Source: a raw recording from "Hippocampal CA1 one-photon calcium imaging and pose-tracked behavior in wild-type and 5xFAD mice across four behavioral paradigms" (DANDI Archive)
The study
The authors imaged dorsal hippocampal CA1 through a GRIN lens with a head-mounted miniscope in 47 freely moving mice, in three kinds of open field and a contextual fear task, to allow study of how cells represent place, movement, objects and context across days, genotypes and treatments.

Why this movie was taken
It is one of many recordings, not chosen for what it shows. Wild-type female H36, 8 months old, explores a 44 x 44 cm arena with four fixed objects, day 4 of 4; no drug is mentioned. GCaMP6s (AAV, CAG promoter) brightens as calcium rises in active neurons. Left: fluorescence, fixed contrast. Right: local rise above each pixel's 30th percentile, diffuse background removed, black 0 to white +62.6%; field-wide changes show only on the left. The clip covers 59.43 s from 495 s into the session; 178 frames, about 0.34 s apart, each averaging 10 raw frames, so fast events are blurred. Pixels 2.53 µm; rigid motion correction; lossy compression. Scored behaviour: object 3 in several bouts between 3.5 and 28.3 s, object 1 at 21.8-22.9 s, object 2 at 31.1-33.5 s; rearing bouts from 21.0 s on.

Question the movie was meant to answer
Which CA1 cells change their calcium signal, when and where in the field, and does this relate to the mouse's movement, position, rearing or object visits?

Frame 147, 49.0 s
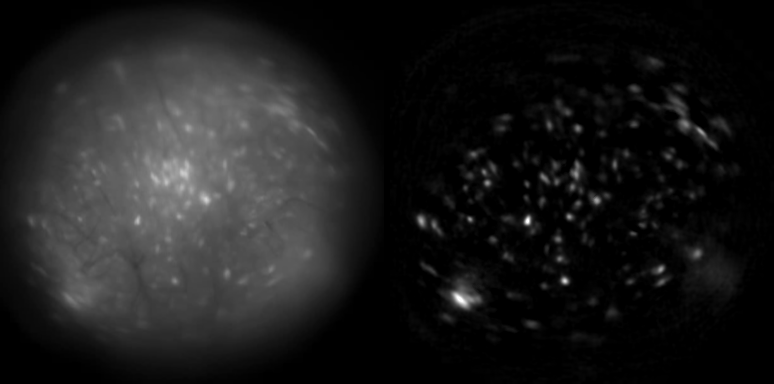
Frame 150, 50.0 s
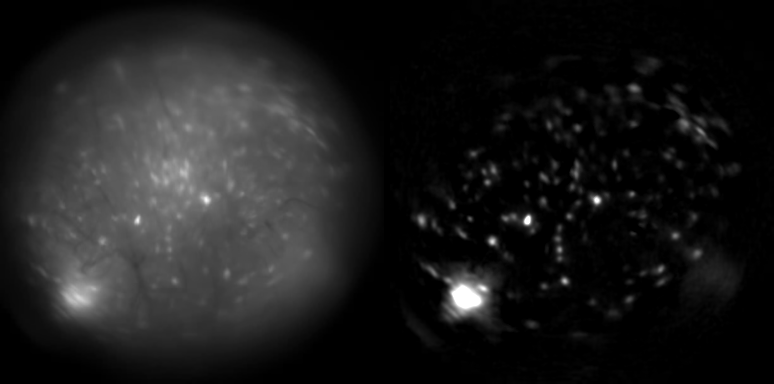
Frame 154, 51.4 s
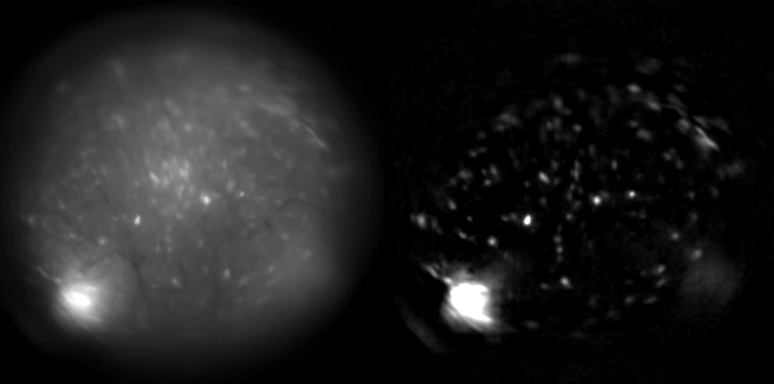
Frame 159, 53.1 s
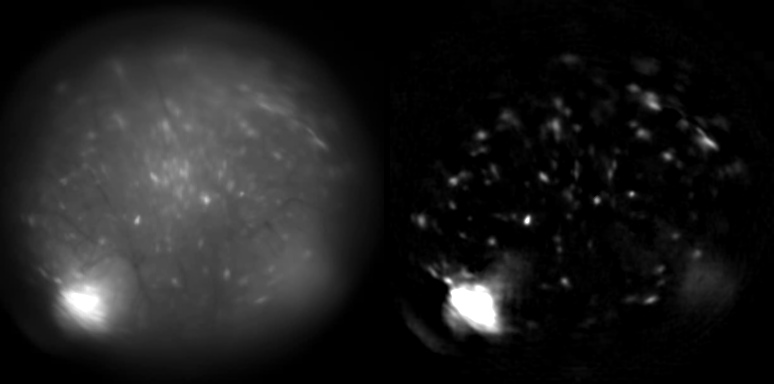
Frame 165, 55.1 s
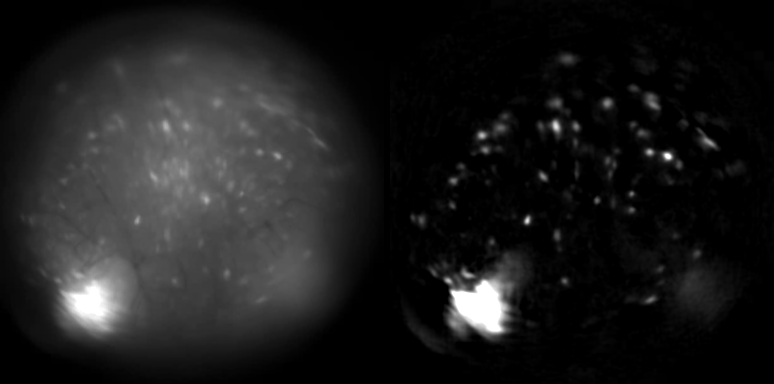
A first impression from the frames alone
A slow calcium event builds for about 8 s, moves inward and resolves into lobes and cell-sized pieces. Frames show faint spots at 47 s, a flare at 49 s, growth to about 54-55 s, then a break into lobes while soma-sized spots light up on the inner flank at 57-59 s. The rise is far slower than a GCaMP6s response to one burst, and the notes measured inward travel of about 7 µm/s. This resembles the calcium micro-waves reported after viral GCaMP expression in CA1 [PMC11265795]. Change from a smooth blob to sharp pieces could mean that out-of-focus tissue (dendrites or other depths) lights first and in-focus somata later, or that deep glow fades and unmasks them. Such events would contaminate place or object analyses. Astrocytes are not excluded under CAG.

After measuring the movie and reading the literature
Slow calcium flare shifts inward in mouse hippocampus
In one normal mouse carrying a virus-delivered calcium sensor, a bright calcium patch built up over about eight seconds at the edge of the imaged hippocampus and shifted inward, resembling a known side effect of such viruses, though cell-by-cell spread was not proven.

The flare is real and odd, but its advance cell by cell is not demonstrated; that test came out against the claim.

Near the end of this clip, faint spots appear at the lower outer lens edge at about 47 s, where 14 quiet control triplets show none. A flare follows, peaks at 54-55 s and covers about 28,000 µm². It then breaks into lobes.

Scattered light from one growing source could mimic spreading. In unsaturated pixels, however, the outer band peaks at 52.1 s and the innermost at 57.1 s, while a simulated stationary source with the same display clipping gives no spread at all. The outside-to-inside order is stronger here than in five other large foci of this mouse (planar fit 0.53 against 0.11-0.28). So the bright patch shifts inward, in 1 of 6 foci. Whether this is a front or neighbouring sources with different time courses cannot be settled.

The individual spots do not settle it. Spots picked from late frames show delay growing with distance (rho 0.79), but spots picked from four other periods do not over the full window (rho -0.05 to 0.40). Eight of 19 brighten after the glow peaks, but so do 44 of 89 in control windows. The inner spots at 57-59 s could be normal activity. Speed ranges from 7 to 67 µm/s by method.

Could processing have made it? Averaging ten raw frames blurs by 0.34 s, far less than the delays; motion correction leaves at most 0.3 px. Timing used the left panel, so background subtraction is not involved. Clipping hides 611 core pixels and helps create the smooth phase; sharp stripes are already there at 49-50 s. The clip cuts off the end of the event.

Large flares occur in 2 of 2 clips of this mouse and 0 of 4 clips from other mice. One-minute excerpts cannot show that those mice lack them.

The nearest paper I opened describes aberrant Ca2+ microwaves after AAV indicator expression in wild-type CA1: 200-300 µm, 5-25 µm/s, at 1e13 vg/ml. Titre and time scale match; the patch here is slightly smaller, the promoter is CAG and the capsid AAV-DJ. I rate this class at 65%. The viral cause is inferred: no dose comparison, LFP, histology or depth measurement is available, and astrocytes or a focal seizure remain possible.

What may be new is one probable case under CAG, by miniscope in a freely moving mouse, not mentioned in the record as read. I found no source paper. Practically, signals from this part of H36's field should be screened before place or object analysis.

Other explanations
1. Two or more fixed neighbouring or differently deep sources with their own time courses, plus scattered light and unmasking, without a propagating front (about 15%). For: peak times form steps, rank-1 variance 0.933 with a 5% second component, similar half-rise spread in other foci, late sharp spots at chance rate. Against: the spatial order is stronger here than in the other five foci. A single stationary source is excluded by the simulation.
2. Astrocytic calcium wave (about 8%). For: CAG is not neuron-restricted, seconds-long course. Against: nothing decisive in the pixels.
3. Focal seizure or spreading depolarisation (about 6%). For: very bright local event. Against: confined, seconds long, the rest of the field keeps normal transients. Rhythmicity cannot be seen in 0.34 s frames.
4. Ordinary place, object or rearing ensemble (about 4%). For: overlaps rearing at 47.9-49.6 s. Against: spots appear at about 47 s, before that bout; the last object bout ended at 33.5 s.
5. Motion, focus or lens-edge artefact (about 2%). Against: shift at most 0.3 px, stable fine contrast in the centre, early spots precede the rearing bout.

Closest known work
PMC11265795 (opened; eLife 2024). Same: confined slow Ca2+ events in wild-type CA1 after AAV GCaMP6s at 1e13 vg/ml, plateau-like, 5-25 µm/s; the authors say other constructs and promoters are not excluded. Differs: synapsin promoter, AAV1/9, two-photon, 200-300 µm, cell recruitment demonstrated. Left as new: a probable example with CAG and AAV-DJ, by miniscope in a freely moving mouse, in an open dataset.
PMC10998915 (abstract only): viral GCaMP6s in dentate gyrus causes tonic-clonic seizures; different region and event.
PMC8663723 (abstract only): spreading depolarisation in hippocampal slices; different preparation.
PMC11592077 (abstract only): in vivo CA1 calcium imaging with MK801; the abstract as shown does not mention waves.

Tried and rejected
- Cell-by-cell recruitment from late spots: withdrawn after a check, because control windows show as many absolute late brighteners (44 of 89) as the event (8 of 19) and the distance order depends on how spots are chosen. The choice of ring does not matter (rho 0.77-0.80).
- 15 µm/s with its bootstrap interval of 11-21: kept only as one of several method-dependent values.
- Smooth blob first, sharp pieces later, as evidence of depth order: rejected, since stripes are sharp at 49-50 s and the core is clipped.
- Directed travel of other foci: not shown.
- The opening mesh as the same structure: fine pattern r = 0.34 against a largest shifted null of 0.19, so only partly the same.

